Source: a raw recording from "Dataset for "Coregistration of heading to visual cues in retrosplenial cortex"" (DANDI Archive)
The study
Awake mice are head-fixed under a two-photon microscope inside a round, air-floated chamber with visual cues on its wall. Calcium activity is imaged in posterior dysgranular retrosplenial cortex while heading relative to the wall changes, to ask how this cortex relates the sense of heading to visual landmarks.

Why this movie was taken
It is one of many recordings in the collection, not chosen for what it shows. Female mouse SKKS091 (Slc17a7-Cre, TITL-GCaMP6s) has GCaMP6s in excitatory neurons; brightening reports calcium rises from firing. One grayscale panel, 1.09 µm per pixel, about 520 µm across. A motor turns the chamber, wall and floor, around the mouse; the wall pattern (stars and bars) repeats every 180 degrees. This is the first, lit rotation block, with rotation already running. Heading starts at 158 degrees; full turns end at 18.0, 35.6 and 53.5 s. Cue positions were not recorded. The clip covers 0 to 59.6 s of a longer recording in 150 frames, 0.4 s apart (assuming 10 raw frames/s; the file states about 20), each averaging 4 raw frames. It is cropped, lightly smoothed and shown at fixed contrast. Sideways motion was corrected; focus shifts and bleaching were not. The view may be rotated or mirrored.

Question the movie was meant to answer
Does the activity of individual neurons vary with heading relative to the chamber, and if so, how?

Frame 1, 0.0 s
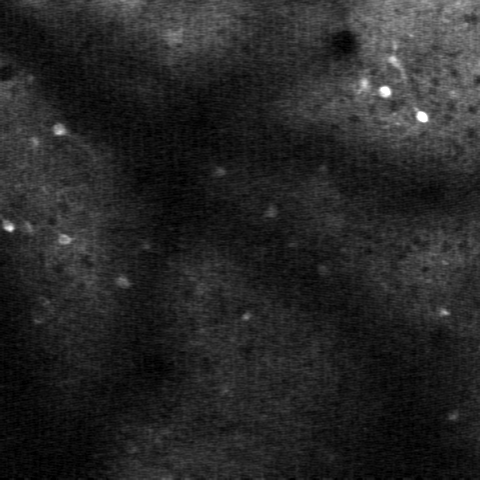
Excitatory neurons of dysgranular retrosplenial cortex sit where visual-cortex input meets head-direction signals from the anterior thalamus, so they can tie landmarks to heading. When such a neuron fires, calcium enters through voltage-gated channels and GCaMP6s brightens within a few hundred milliseconds, then fades over a second or more, so each flare trails its spikes. Because the chamber turns while the head stays fixed, landmarks sweep past without matching vestibular input. A neuron driven by the wall pattern alone should respond at two headings 180 degrees apart, about 9 s apart here; one holding a single heading should respond once per turn, about every 18 s.

At this moment, with rotation already under way, only a sparse set of neurons stands out. Two compact somata saturate in the brightest patch of neuropil, near a process that is probably a dendrite, and several dimmer cells lie scattered, some as rings because GCaMP is largely kept out of the nucleus. Small dark holes in the neuropil are probably quiet or unlabelled cell bodies, and the broad dark bands are probably shadows of surface vessels, so dimness there does not mean silence. One frame cannot separate firing from high resting fluorescence, or in the two brightest cells, indicator overload; repeated changes across turns will.

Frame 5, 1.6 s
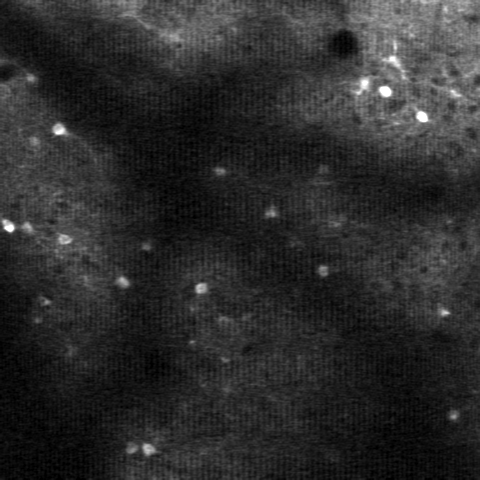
Several excitatory neurons probably began firing as the chamber turned about 30 degrees, in staggered order rather than as one volley. A ring-shaped soma near the middle of the field brightens from 0.8 s and keeps climbing. A neuron between it and the right-hand neuropil, and one of a pair of neighbouring somata far below, follow by 1.2 s, and the pair's second cell stands out by 1.6 s. Such gradual rises suit GCaMP6s, in which calcium from successive spikes adds up. Another small cell below the middle fades, so the active set may be turning over.

Some of this may not be firing. By 1.6 s the dendrite-like processes beside the saturated pair and a thin fibre at the far edge brighten and sharpen together, which suggests that the brain settled or shifted slightly in depth, bringing different structures into focus. The saturated pair stays clipped and uninformative. Heading tuning is still untested; a wall-pattern response in these cells should return about 9 s from now, a single-heading response after about 18 s.

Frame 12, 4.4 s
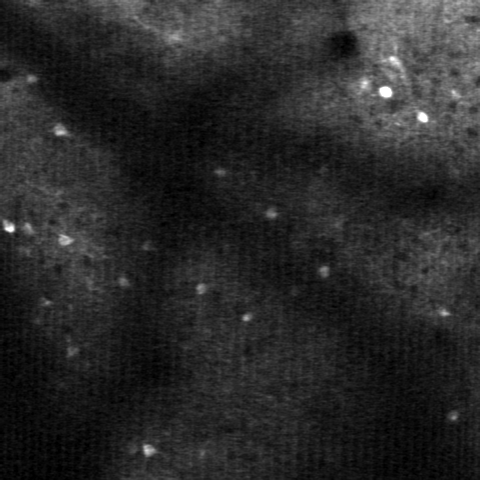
At least two excitatory neurons probably changed their firing as the chamber turned through another 55 degrees or so. A ring-shaped left-hand neuron brightens from 1.6 s, nearly saturates at 3.2 to 3.6 s and falls back by 4.4 s. A small soma about 60 µm from the ring-shaped cell near the middle, the one that faded by 1.6 s, stays faint until 3.2 s and climbs steadily to 4.4 s, suiting accumulating calcium from repeated spikes. Meanwhile the ring-shaped soma near the middle and a cell to its left dim, and one of the lower pair nearly disappears while its partner stays bright. These neighbours therefore do not share one common drive, and the active set is probably changing with heading or time.

Focus still complicates this. By 4.4 s the processes beside the saturated pair and the thin fibre at the far edge soften and dim, undoing their earlier sharpening, so some of the somatic fading may be a shift in depth, and the small soma could partly be coming back into focus. A wall-pattern response should bring the left-hand neuron up again near 12 s and the small soma near 13 s; a single heading, near 21 and 22 s.

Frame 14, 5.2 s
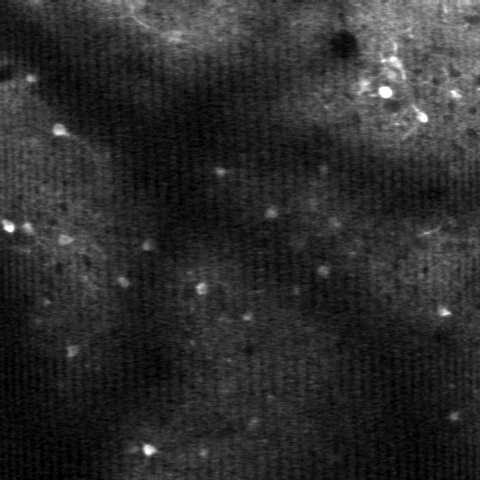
The imaged plane probably moved back toward its depth at 1.6 s, so most changes over these 16 degrees of rotation cannot be read as firing. Dendrite-like processes beside the saturated pair sharpen from 4.8 s, the lower saturated soma shows two thin branches, and the fibre at the far edge and another in the right-hand neuropil stand out by 5.2 s. Calcium entry could light a cell's dendrites, but unrelated processes across the field sharpening together favour tissue movement.

This weakens two earlier readings. The ring-shaped soma brightens again as the processes sharpen, just as it dimmed when they softened, while the soma that appeared near it by 4.4 s now fades. Both may be passing through focus in opposite directions rather than taking turns firing. A neuron at the lower edge of the right-hand neuropil also brightens and could be active, but its timing matches the shift. Only repeats at matching headings and matching focus would show tuning.

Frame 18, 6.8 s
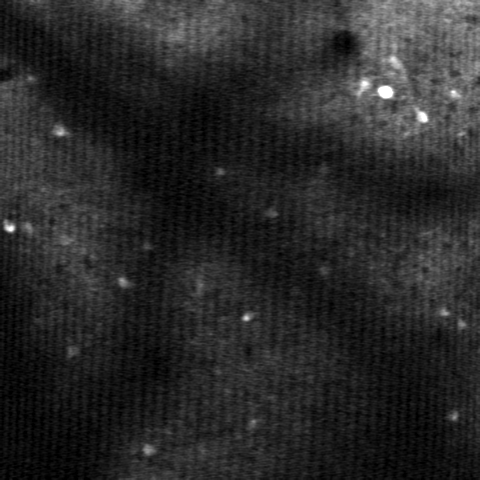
The tissue probably drifted in depth again, and this explains most of the changes over these 33 degrees of rotation better than neurons taking turns firing. The ring-shaped soma fades to a smear from 5.6 s, along with the fibre at the edge of the right-hand neuropil, while the soma about 60 µm from it brightens by 6.4 s. These two cells have now reversed together more than once as the processes sharpened and softened, and the second cell's return about 2.4 s after its earlier peak fits neither the 9 s nor the 18 s repeat.

The drift looks gradual. Beside the saturated pair, a neuron gains a compact body and short process by 6.0 s, and dendrite-like processes stay sharp until 6.4 s, then soften. The neuron at the lower edge of the right-hand neuropil dims as another appears about 25 µm away. The bright soma of the lower pair also dims over about a second, which could be calcium clearance after firing, but focus loss would look the same.

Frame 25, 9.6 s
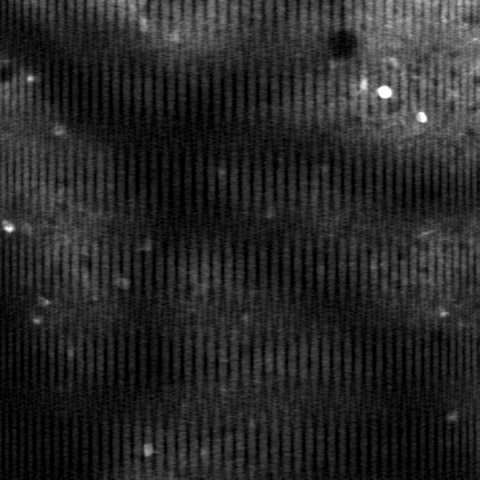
The imaged plane probably drifted further in depth during these 57 degrees or so of rotation, because separate excitatory neurons dim together while other structures come into view. The soma about 60 µm from the ring-shaped cell fades from 7.6 s and is barely visible by 9.6 s. Several left-hand somata and the outer cell of the pair below the right-hand neuropil also weaken. Meanwhile the fibre at the edge of that neuropil sharpens by 8.0 s and persists.

The ring-shaped soma strengthens slightly at 8.0 s as its neighbour fades, but both are faint by 9.6 s, so a simple exchange between two depths is not enough. Both may have left focus, or calcium may be clearing after firing.

Two small bodies emerge close together at the left from 8.8 s, and another brightens near the left edge at 9.6 s. These could be newly active neurons, but stronger striping and the focus change make that uncertain. The wall-pattern test for the ring-shaped cell is only now coming due.

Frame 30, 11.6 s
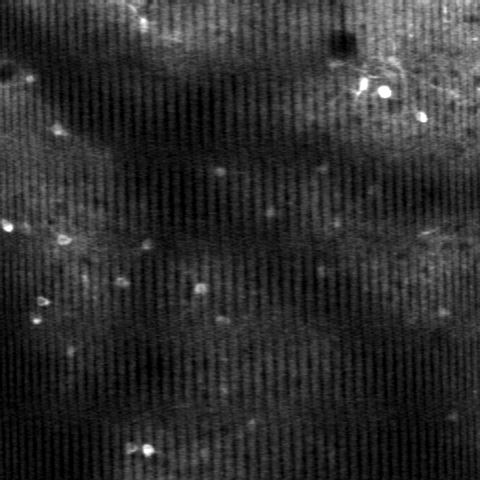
The ring-shaped neuron near the middle probably fired again during these 41 degrees or so of rotation, on time for the first wall-pattern test, although the imaged plane also returned close to its depth at 1.6 s. The soma reappears faintly at 10.4 s, is distinct by 10.8 s and climbs to 11.6 s. The lower pair follows, one cell brightening by 11.2 s and its partner emerging at 11.6 s, the same order as about 10 s earlier. Short processes beside the saturated pair emerge from 10.8 s, but the longer dendrite-like process returns only at 11.6 s, when the ring-shaped soma was already bright. Refocusing is therefore a weaker explanation for that soma than for the lower pair.

The neuron beside the larger saturated soma brightens from 10.4 s along with its short process, perhaps combining firing with better focus. At the left, one of the two small bodies resolves into a ring, confirming a soma rather than striping. The left-hand neuron that peaked at 3.2 to 3.6 s, lost by 9.6 s, returns as a ring at 11.6 s, fast enough for a spike burst or a depth shift. Somata across the field brighten in that same step, while the cell below the right-hand neuropil is dimmer than at 9.6 s until then.

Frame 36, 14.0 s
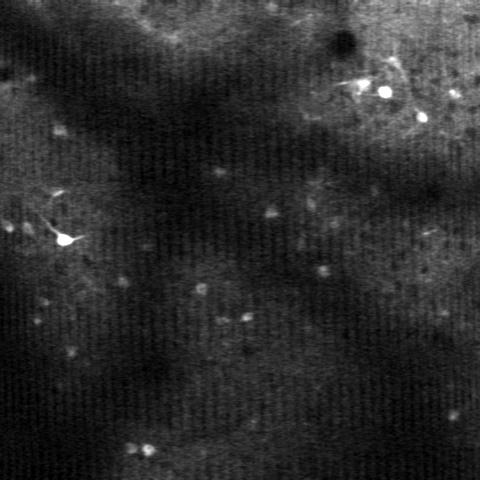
One excitatory neuron at the left fired strongly, the clearest activity so far. The ring-shaped soma that returned at 11.6 s jumps to saturation by 12.0 s, its dark nucleus lost in the glare and two dendrite-like processes lit, one reaching roughly 35 µm. Other somata, including one about 40 µm away, also brighten in that step, so refocusing or a shared drive contributes. However, they stay far dimmer, and this soma remains clipped through 14.0 s, well above any level it reached at similar sharpness before, so a spike burst is likely. Calcium probably rose through soma and dendrites together; continued spiking and slow clearance cannot be separated.

The same neuron had a smaller rise peaking at 3.2 to 3.6 s, about half a turn earlier, which a wall-pattern response would predict, though its much larger size now needs another cause. Repeats near 21 s or only near 30 s would be more telling.

The ring-shaped soma near the middle halves by 12.8 s while the field stays sharp, which suits clearance after firing. A soma just left of the right-hand neuropil brightens at 12.0 s and holds, while two small left-hand somata fade gradually. From about 13.6 s a short process above the firing neuron and processes beside the saturated pair sharpen, so depth drift probably resumes.

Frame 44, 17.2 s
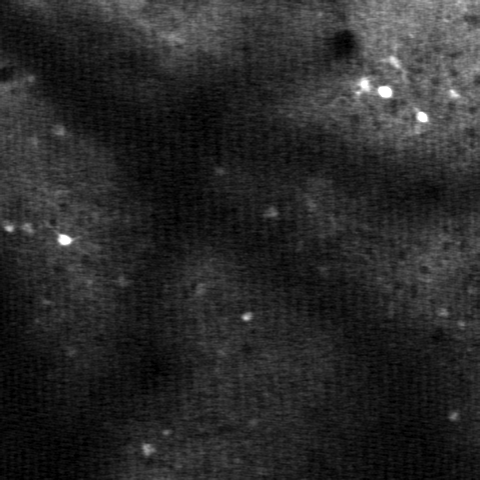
The strongly firing neuron at the left probably still holds raised calcium after about 105 degrees of rotation since 12.0 s. Its soma stays clipped, so the peak and early decay are hidden. One brief burst should largely clear in 5 s, so this suggests prolonged firing or a very large transient. Its dendrites mostly drop out by 15.6 s, and one partly returns at 16.0 s before fading. That looks more like focus than clearance, because unrelated fibres change too.

Depth drift explains most other changes. The fibre in the right-hand neuropil is lost by 15.2 s, while the lower saturated soma gains a process beneath it at 15.6 to 16.0 s, then loses it. The soma just left of that neuropil and one of the lower pair fade, and many cells are dimmer by 17.2 s.

A compact soma below the middle resists this dimming, brightening at 16.0 s as its faint neighbour disappears. It may be active, but different depths could also separate the two.

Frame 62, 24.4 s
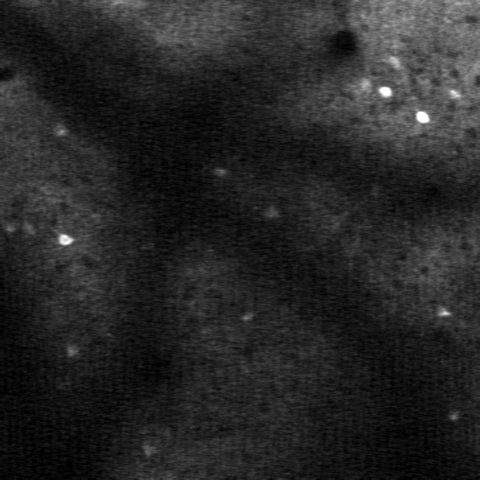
The strongly firing neuron at the left finally begins to lose calcium signal, so its response outlasted half a turn. Its soma stays clipped at 23.2 s but shows a ring and darker nucleus again by 24.4 s. Clearance is likely after so long, although nearby cells dim too and focus may contribute. Its dendrite reappears at 22.0 s, but because the soma was already clipped, the wall-pattern test near 21 s is undecided; the single-heading test near 30 s remains open.

Refocusing clouds the other repeats. Two somata near the middle strengthen at 20.4 to 20.8 s, just as separate processes beside the saturated pair sharpen, then dim by 24.4 s as those soften. The ring-shaped soma near the middle barely brightens at 20.8 s, so its wall-pattern response is weak or absent on this pass despite the better focus. Depth has now come back near 1.6, 11.6 and 20.8 s, close to half-turn spacing, so motion alone could mimic a wall-pattern response.

One of the two cells below the right-hand neuropil instead brightens from 23.2 to 24.0 s while many others fade. It may be firing, though its own depth could explain this.

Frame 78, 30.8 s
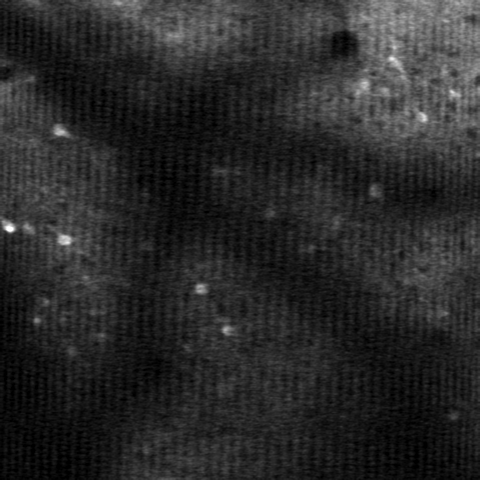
The two long-saturated neurons finally lose calcium signal over about 130 degrees of rotation. The upper one drops out of saturation by 27.6 s and is nearly lost in the neuropil by 30.8 s; its partner is clearly dimmer by 28.8 s and keeps shrinking. The dendrite-like process beside them is sharp again at 30.8 s, as it was at 1.6 s when both somata were clipped, so focus alone is an unlikely cause. This weakens my opening suggestion of indicator overload. Prolonged firing that waned is more likely, and because the upper cell stayed clipped for over a full turn, and the lower nearly so, heading alone does not explain it.

The soma at the far-left edge brightens again from 25.6 s and saturates at 26.8 s and from 29.2 s, probably firing. The earlier left-hand neuron rebrightens at 27.2 s, fades to 30.0 s and rises modestly at 30.8 s, each time as processes sharpen, so its single-heading test gives no clear burst.

The ring-shaped soma near the middle returns abruptly at 29.6 s, before the field sharpens, so firing is likelier than refocusing. That is about one full turn after its rise at 10.8 to 11.6 s. Another soma below it appears by 30.8 s with small left-hand cells, where refocusing may contribute.

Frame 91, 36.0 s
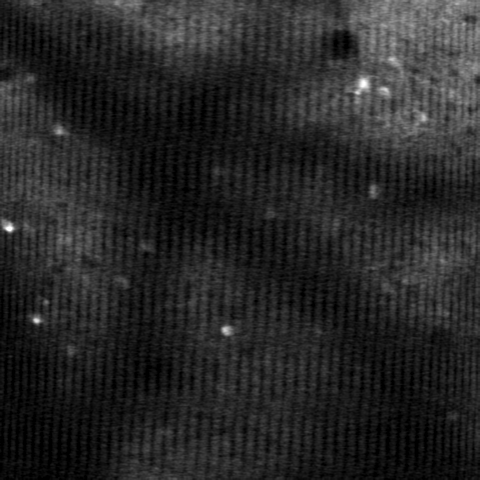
The neuron with short processes beside the upper of the two long-saturated cells probably fires over these 106 degrees or so of rotation. It recovers by 32.4 s and saturates with its processes visible by 33.6 s, while the dendrite-like process nearby gets no sharper than at 30.8 s, so refocusing alone is a weaker explanation. The upper long-saturated neuron, about 25 µm away, rises only partly, from 34.0 s as the field sharpens. It stays up at 35.2 s after the processes soften and dims by 36.0 s, more like a brief burst than a full recovery. Its lower partner rebrightens briefly at 32.4 s and then fades, so the pair's pause largely continues.

The earlier strongly firing left-hand neuron fades steadily from 31.6 s and is nearly lost by 34.4 s, with no more than a modest rise near 31 s at its single-heading test. Calcium clearance is likely, but the ring-shaped soma near the middle fades too and new left-hand bodies emerge by 34.4 s, so depth drift probably contributes. Against that trend, a small left-hand soma climbs towards saturation and the far-left-edge neuron stays clipped. The neuron below the middle brightens sharply at 35.6 s as the field softens, so it probably fired.

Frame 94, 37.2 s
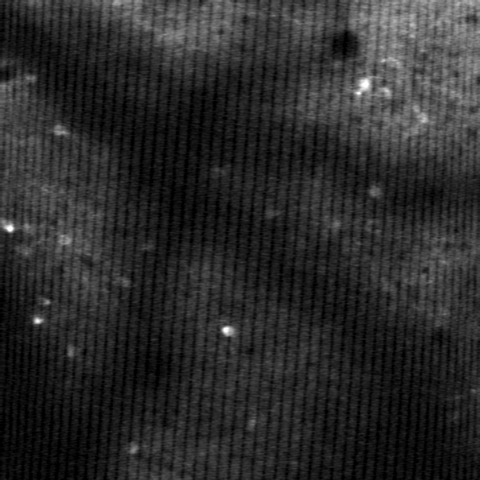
The imaged plane probably shifted in depth again during these 24 degrees or so of rotation, and this explains most of the new somata better than fresh firing. The neuron with short processes beside the upper long-saturated cell blurs by 36.8 s, then sharpens abruptly at 37.2 s with its process, together with fibres in the surrounding neuropil and several left-hand cells. Two somata far below emerge in the same step, one barely detectable at 36.8 s, the other not seen before 37.2 s. Shared timing across such separate structures favours movement, although some cells could also be firing.

The neuron below the middle dips slightly before brightening to near saturation at 37.2 s. It may have fired again, but focus gain fits equally well. The far-left-edge neuron stays clipped, consistent with continued raised calcium.

Heading now nearly matches that at 1.6 s, when processes also sharpened, so focus tied to rotation remains a serious alternative to tuning.

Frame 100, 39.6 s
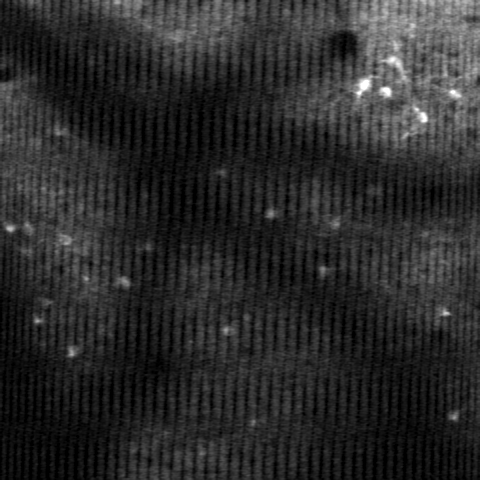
The two long-saturated neurons' patch of neuropil probably combines renewed firing with a further depth shift during these 49 degrees or so of rotation. The lower of the pair brightens by 38.0 s, before its thin branch is clear, so calcium may be rising. Everything blurs at 38.8 s; at 39.2 s that branch, the dendrite-like process above and the upper of the pair sharpen together, as refocusing would do. Another body farther out stands out by 39.6 s.

The neuron below the middle stays near saturation until 37.6 s, then fades smoothly through both the blur and the sharpening. That suits calcium clearance after a burst, but at least two other somata disappear while several emerge near the middle and lower edge, so drift contributes.

At roughly this heading two turns ago (4.4 s), the processes softened; now they are at their sharpest. This weakens my suggestion that focus strictly follows rotation.

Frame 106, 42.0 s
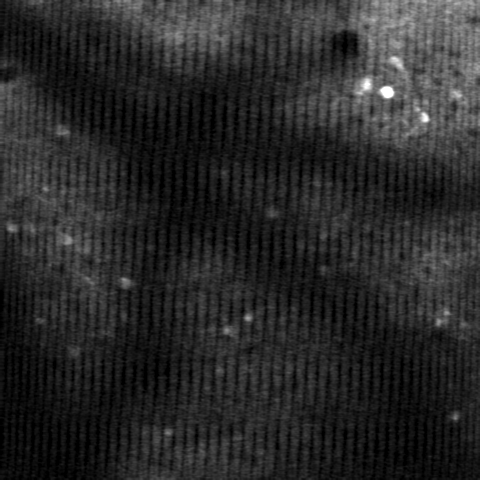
The upper of the long-saturated pair fired over these 49 degrees or so of rotation, among the clearer activity so far. This compact soma, about 25 µm from the neuron with short processes, is at its dimmest at 40.0 s, climbs through 40.8 s and saturates by 41.2 s, a rise of about a second that suits GCaMP6s summing calcium from successive spikes. It stays clipped at 42.0 s while its neighbour, the dendrite-like process and a fibre farther out soften, so focus gain is an unlikely cause. Its partial rise near 34.4 s came about 7 s earlier, less than half a turn, so the two do not yet fit the wall pattern. Rises near both 50 and 59 s would support the pattern; one near 59 s alone would support a single heading.

Elsewhere, drift in depth probably dominates: several left-hand somata fade gradually, while new bodies emerge below the middle, below the right-hand neuropil and near the lower edge by 42.0 s. The far-left-edge neuron also dims, perhaps through calcium clearance.

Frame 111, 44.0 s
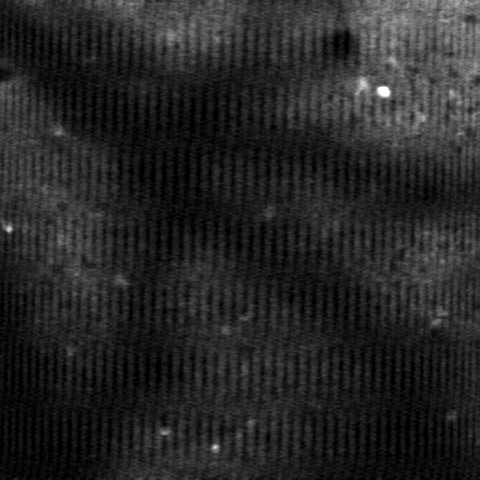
The compact neuron in the long-saturated pair's patch still holds high calcium through another 41 degrees or so of rotation. Its soma stays clipped while its neighbour with short processes, the outer soma and the dendrite-like process all dim, which suits continued firing or slow clearance better than focus gain.

Depth drift probably accounts for much of that dimming, because the two somata below the middle and several left-hand cells fade too, and a short fibre near the patch's lower edge appears at 42.8 s and weakens by 44.0 s.

Two neurons near the lower edge may be firing in sequence. One brightens by 42.8 s and dims by 44.0 s; the other, about 60 µm away, first shows at 42.8 s and climbs steadily, as summed calcium would, though different depths could give the same order. The far-left-edge neuron rebrightens from 43.2 s while other left-hand cells fade, so either it resumed firing or its earlier dimming was focus rather than clearance.

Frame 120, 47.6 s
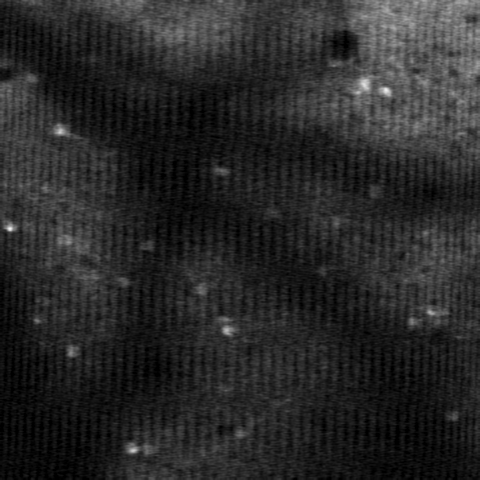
The compact neuron in the long-saturated pair's patch probably begins clearing calcium over these 73 degrees or so of rotation. It stays clipped through 45.2 s, then shrinks and leaves saturation by 47.2 s, a smooth decline that suits waning firing. However, its neighbour with short processes brightens meanwhile, so a depth shift could also produce this exchange. Its predicted rise near 50 s remains untested.

Drift probably explains much of the rest. Both neurons near the lower edge fade together by 45.6 s, just as fine processes appear around them, and two other bodies stand out there by 47.2 s, which weakens my suggestion that they were firing in sequence. From 46.4 s, somata below the middle, near the middle and at the left emerge together, and one left-hand cell gains a thin process. This comes about half a turn after the similar emergence at 37.2 s, so a wall-pattern response and rotation-linked focus again predict the same timing.

The cells below the right-hand neuropil brighten earlier, by 45.2 s, and one may have fired before dimming at 47.2 s. The far-left-edge neuron stays bright.

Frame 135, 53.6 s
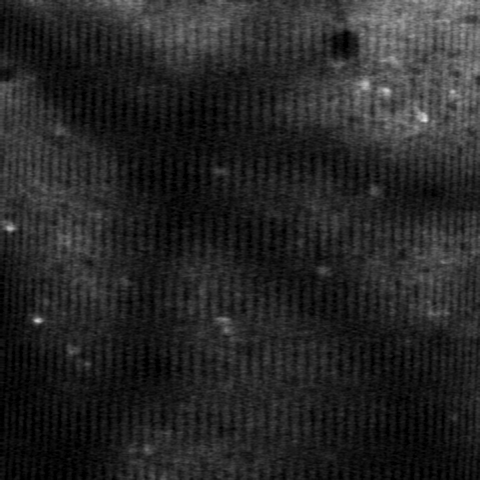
The compact neuron in the long-saturated pair's patch probably kept clearing calcium, and the rise a wall-pattern response predicted near 50 s did not come. It is faint by 49.6 s and regains only modest brightness at 52.8 s, when neighbouring processes sharpen. Over these 121 degrees or so of rotation, this counts against a wall-pattern response in that cell.

In the same patch, its lower partner probably combines refocusing with renewed firing: processes come into view at 50.4 s, blur at 51.6 s and sharpen again at 52.8 s, when the partner reappears as an angular body with two branches. It stays bright at 53.6 s as its branches fade, so it may also be firing.

The ring-shaped neuron near the middle peaks at 50.0 s, about one full turn after its last rise, and fades by 51.2 s. That peak coincides with refocusing, so it is weak support for tuning. The left-hand neuron with a thin process fades from 48.8 s without recovering at either sharpening, which favours calcium clearance. The neuron below the middle is bright at 48.8 s, then fades likewise. Far below, one of two neighbours dims before the other peaks at 50.0 s, so firing and depth remain inseparable there.

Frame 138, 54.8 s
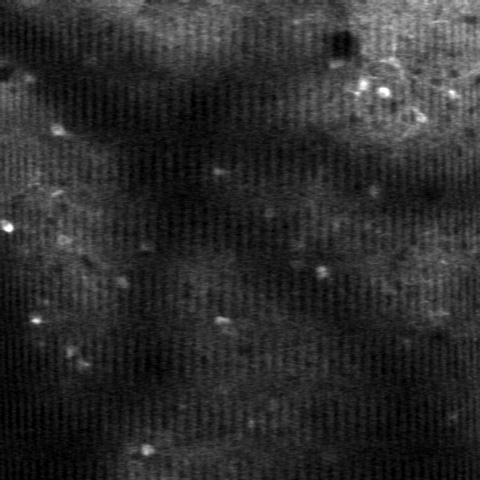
The compact neuron in the long-saturated pair's patch probably fired again over these 24 degrees or so of rotation. Its soma is clearly brighter by 54.4 s, while the neuropil is still blurred and its lower partner dims, so calcium probably rose before the focus improved. This rise comes about 13 to 14 s after its climb to saturation at 41.2 s, fitting neither half-turn nor full-turn spacing. The far-left-edge neuron also brightens by 54.4 s, before the focus change, and may have fired again.

At 54.8 s the imaged plane probably jumped in depth: curved processes around the patch, its neighbour's short process and a fibre at the left sharpen together, while somata at the left, below the middle and far below brighten in the same step. With the similar step at 11.6 s, this is the largest field-wide brightening so far, so shared activity during a movement may also contribute. Sharpening came at nearly this heading at 1.6 and 37.2 s, which partly revives a rotation-linked focus change. Other sharpenings in between show that heading is not its only cause.

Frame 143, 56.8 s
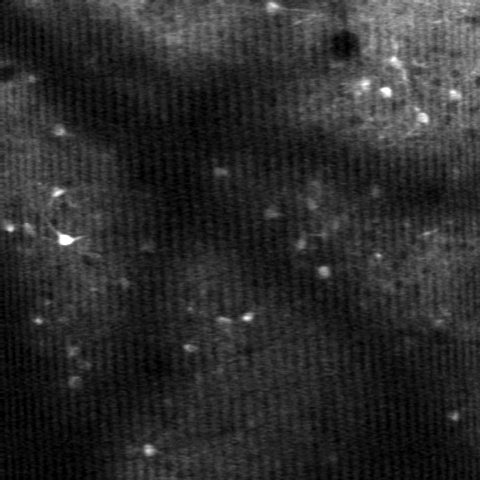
One left-hand excitatory neuron fired strongly over these 41 degrees or so of rotation, as clear an event as the burst at 12.0 s. Its faint ring-shaped soma brightens with its processes at 55.2 s and keeps climbing through 55.6 s, when much of the field dims, so focus gain alone is unlikely. By 56.4 s it saturates and its dark nucleus is lost, and by 56.8 s its dendrites stand out, as sustained spiking would produce. Its position and dendrites match the cell that fired at 12.0 s. The gap is about two and a half turns, a spacing that fits the wall pattern, but with only a modest, focus-linked rise near 31 s and none near 39 or 48 s, the response is not reliable. Both bursts instead began within about half a second of a field-wide brightening, so movement or arousal could be driving them.

A neuron about 50 µm away also brightens steadily and may be firing, while the far-left-edge neuron dims, perhaps clearing calcium. Depth drift probably contributes elsewhere: somata near and below the middle and at the upper and lower edges emerge from 56.0 to 56.8 s.

